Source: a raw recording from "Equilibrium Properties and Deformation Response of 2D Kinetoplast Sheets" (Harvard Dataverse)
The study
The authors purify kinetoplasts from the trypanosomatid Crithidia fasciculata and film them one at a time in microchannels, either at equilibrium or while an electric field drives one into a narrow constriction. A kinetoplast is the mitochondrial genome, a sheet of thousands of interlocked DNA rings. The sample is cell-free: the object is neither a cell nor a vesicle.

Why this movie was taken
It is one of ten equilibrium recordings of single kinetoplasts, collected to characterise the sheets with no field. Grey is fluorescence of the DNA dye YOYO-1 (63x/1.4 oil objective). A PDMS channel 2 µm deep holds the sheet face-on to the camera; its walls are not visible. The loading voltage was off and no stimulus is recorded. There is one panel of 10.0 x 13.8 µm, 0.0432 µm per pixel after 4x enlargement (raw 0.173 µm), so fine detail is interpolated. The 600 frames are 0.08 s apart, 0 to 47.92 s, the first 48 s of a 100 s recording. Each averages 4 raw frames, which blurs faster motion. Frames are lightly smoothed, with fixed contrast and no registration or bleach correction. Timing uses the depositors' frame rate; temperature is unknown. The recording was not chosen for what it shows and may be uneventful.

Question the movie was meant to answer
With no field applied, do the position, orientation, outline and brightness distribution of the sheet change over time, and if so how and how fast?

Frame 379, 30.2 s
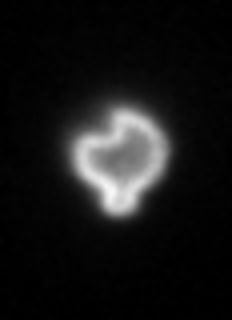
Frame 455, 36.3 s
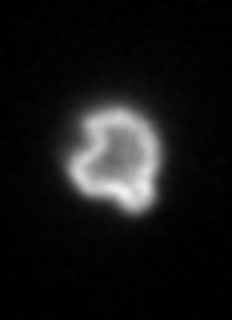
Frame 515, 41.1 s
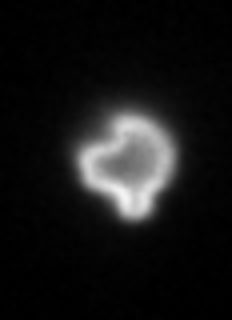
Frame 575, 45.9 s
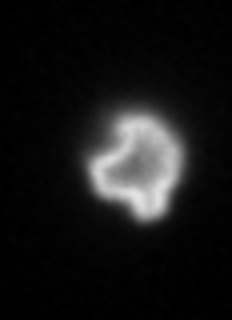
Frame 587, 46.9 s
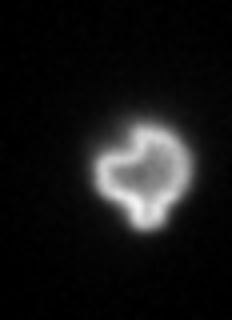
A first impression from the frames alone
Edge shape tracks orientation: the pouch leans and the shoulder kinks when the sheet is turned counterclockwise. Seen after the switch: near 31.4, 36.3-38.2 and 43.7-45.0 s, when the lobes are turned furthest counterclockwise, the pouch leans sideways and the shoulder side is flat or bent. Near 30.2, 39.6, 41.0 and 46.9-47.8 s, at smaller angles, the pouch is more upright and symmetric and the shoulder smoother. Before the switch the same side is a smooth arc at the most clockwise angles (15.0-19.1 s) and kinked at more counterclockwise ones (2.7, 9.5, 27.3-28.6 s). The notes describe rocking and flexing together but do not treat them as correlated. Inference: a thermally moving sheet in an isotropic slit should have no shape dependence on lab angle. Either one soft bending mode is being read partly as rotation, bending and turning are hydrodynamically coupled, or something fixed in the channel bends the edge.

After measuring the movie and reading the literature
Sheet's edge shape follows orientation; optics suspected
In one movie the outline of a floating DNA sheet changes very slightly with the direction it points, but the effect on its pouch reverses midway, and a one-sided blur seen in all four movies checked may cause part of it, which is not proven.

Tests this claim needs but lacks: a measured point-spread function, deblurring of the sister movies, and the last 52 s. None can now be run. The source paper could not be opened.

A kinetoplast drifting in a field-free slit should keep the same average outline whichever way it points. The first reader thought pouch and shoulder bent when the sheet turned counterclockwise.

Seen, in one sheet: after the switch, pouch lean rises with counterclockwise angle (r = 0.64, in both halves); before it, the same lean falls (-0.39). The shoulder keeps its sign but is weak (0.36, 0.35), and after the switch is no better than borrowed angles. A first lean index disagreed in both segments (0.04, 0.38), so the lean result depends on a measure chosen afterwards. Average outlines at the extremes differ by only 0.05-0.06 um, a third of a raw pixel. The outline as a whole predicts orientation in this movie and in 2 of 3 others.

The cause is inferred. Flexing misread as turning is too small (1.8 degrees, unrelated to lean). Bending that drives turning is unlikely, since the sign reverses, but a weak relation to turning speed exists before the switch. No tether was found. Uniform stretching explains 1-5%.

Imaging is the main suspect. Glow outside the edge is stronger upward in 4 of 4 movies after body features are removed. In this movie, three deblurring functions that nearly cancel the glow reduced lean to 0.22-0.40 after the switch and to between -0.10 and +0.10 before; symmetric ones left about 0.5 and -0.25. Against this, a downward function left 0.39, a simulation gave too small an effect, whole-outline prediction after the switch fell no more than with symmetric functions, and M9 has the glow without the coupling. I therefore give optics about 45% as the main cause of the lean, and make no claim for the shoulder.

Could handling of the data have made it? Raw sampling, smoothing and enlargement with a symmetric blur gave almost no lean change in simulation. Averaging four raw frames was not tested. Cutting segments at the switch narrows the angle range and may flatter correlations; 48 of 100 s were seen.

Conclusion: partly confirmed, sub-pixel, cause unsettled and best treated as a suspected imaging artefact. The nearest paper opened, PMC13565817, covers joint internal and overall Brownian motion in general; it leaves only this unexplained orientation dependence as possibly new. Searches found no report of it in kinetoplasts.

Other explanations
1) Soft bending misread as rotation. Against: lobes flex against the whole by 1.8 deg sd, unrelated to lean (r 0.10), while 5.7 deg per sd of lean is needed. For: reference-frame effects dominate increments in local frames; margin-only angle lowers r to 0.34, though that fit is poorly constrained. About 0.05.

2) Hydrodynamic coupling of bending and turning. Against: changes of 0.05 um would have to accompany about 6 deg; sign reverses; no velocity relation after the switch. For: weak velocity relation before (-0.28, -0.36). No model was run. About 0.08.

3) Something fixed in the channel. Against pinning: no pivot (residual 0.92-1.00), centroid diffuses. For weak confinement: angle spread narrower than a free walk (P 0.04, 0.05), but segments were cut at the switch. Flow: M9 drifts most and shows no coupling. About 0.15.

4) Uniform lab stretch. Fitted about 1%, explains 1-5% of outline variance; removal changes prediction by at most 0.04. About 0.02.

5) Slow co-drift by chance. Against for lean: repeats in both halves, beats the nulls used. Plausible for the shoulder. About 0.10 for lean.

6) Lab-angle-dependent rim brightness (illumination, blur or dye polarisation). For: rim brightness and edge steepness predict angle as well as the outline (0.80/0.80; 0.72/0.86); removing each movie's own lab harmonics cuts brightness prediction (0.77 to 0.42, 0.82 to 0.55; M48 0.76 to 0.29). Against: coefficients differ among movies, and sister coefficients remove nothing from this movie (0.80, 0.83). Whether brightness moves the outline is untested.

Remaining about 0.15: mixture or unidentified.

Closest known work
Nearest paper opened: PMC13565817 (passages read), a review of flexible-macromolecule dynamics: internal fluctuations accompany and affect overall Brownian motion. Same: shape fluctuation alongside rotation. Differs: simulation of dilute macromolecules; the passages read contain no outline that depends on lab angle and no catenated sheet. Left as new: only an unexplained, sub-pixel orientation dependence in one sheet, not shown to be physical.
Seen as search abstracts only, not opened: PMC7067800, rigid microhelix with coupled translation and rotation; PMC4658163, asymmetric pupil aberrations distorting measured positions; PMC5017529, coma and measurement precision.
No search result described orientation-dependent kinetoplast outlines.

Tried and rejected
First lean index (tip position): r 0.04 after, 0.38 before, a sign opposite to the later neck index. Local-frame maps: dominated by reference-frame effects. Parametric PSF fit: asymmetric barely better than symmetric (0.01855 against 0.01865). Blind deconvolution failed to recover the halo, so its null result is not counted. Forward simulation: too small an effect; over-smooth object. Symmetric PSF with raw-pixel sampling gave slopes near zero. Lab strain: 1-5%. Lab harmonics of curvature: at most 2%, prediction unchanged. Sister brightness coefficients: no effect. Pivot: none.
Not run: measured PSF, deblurring in sister movies, motion-blur test, last 52 s, Compression.avi. No calls remain.

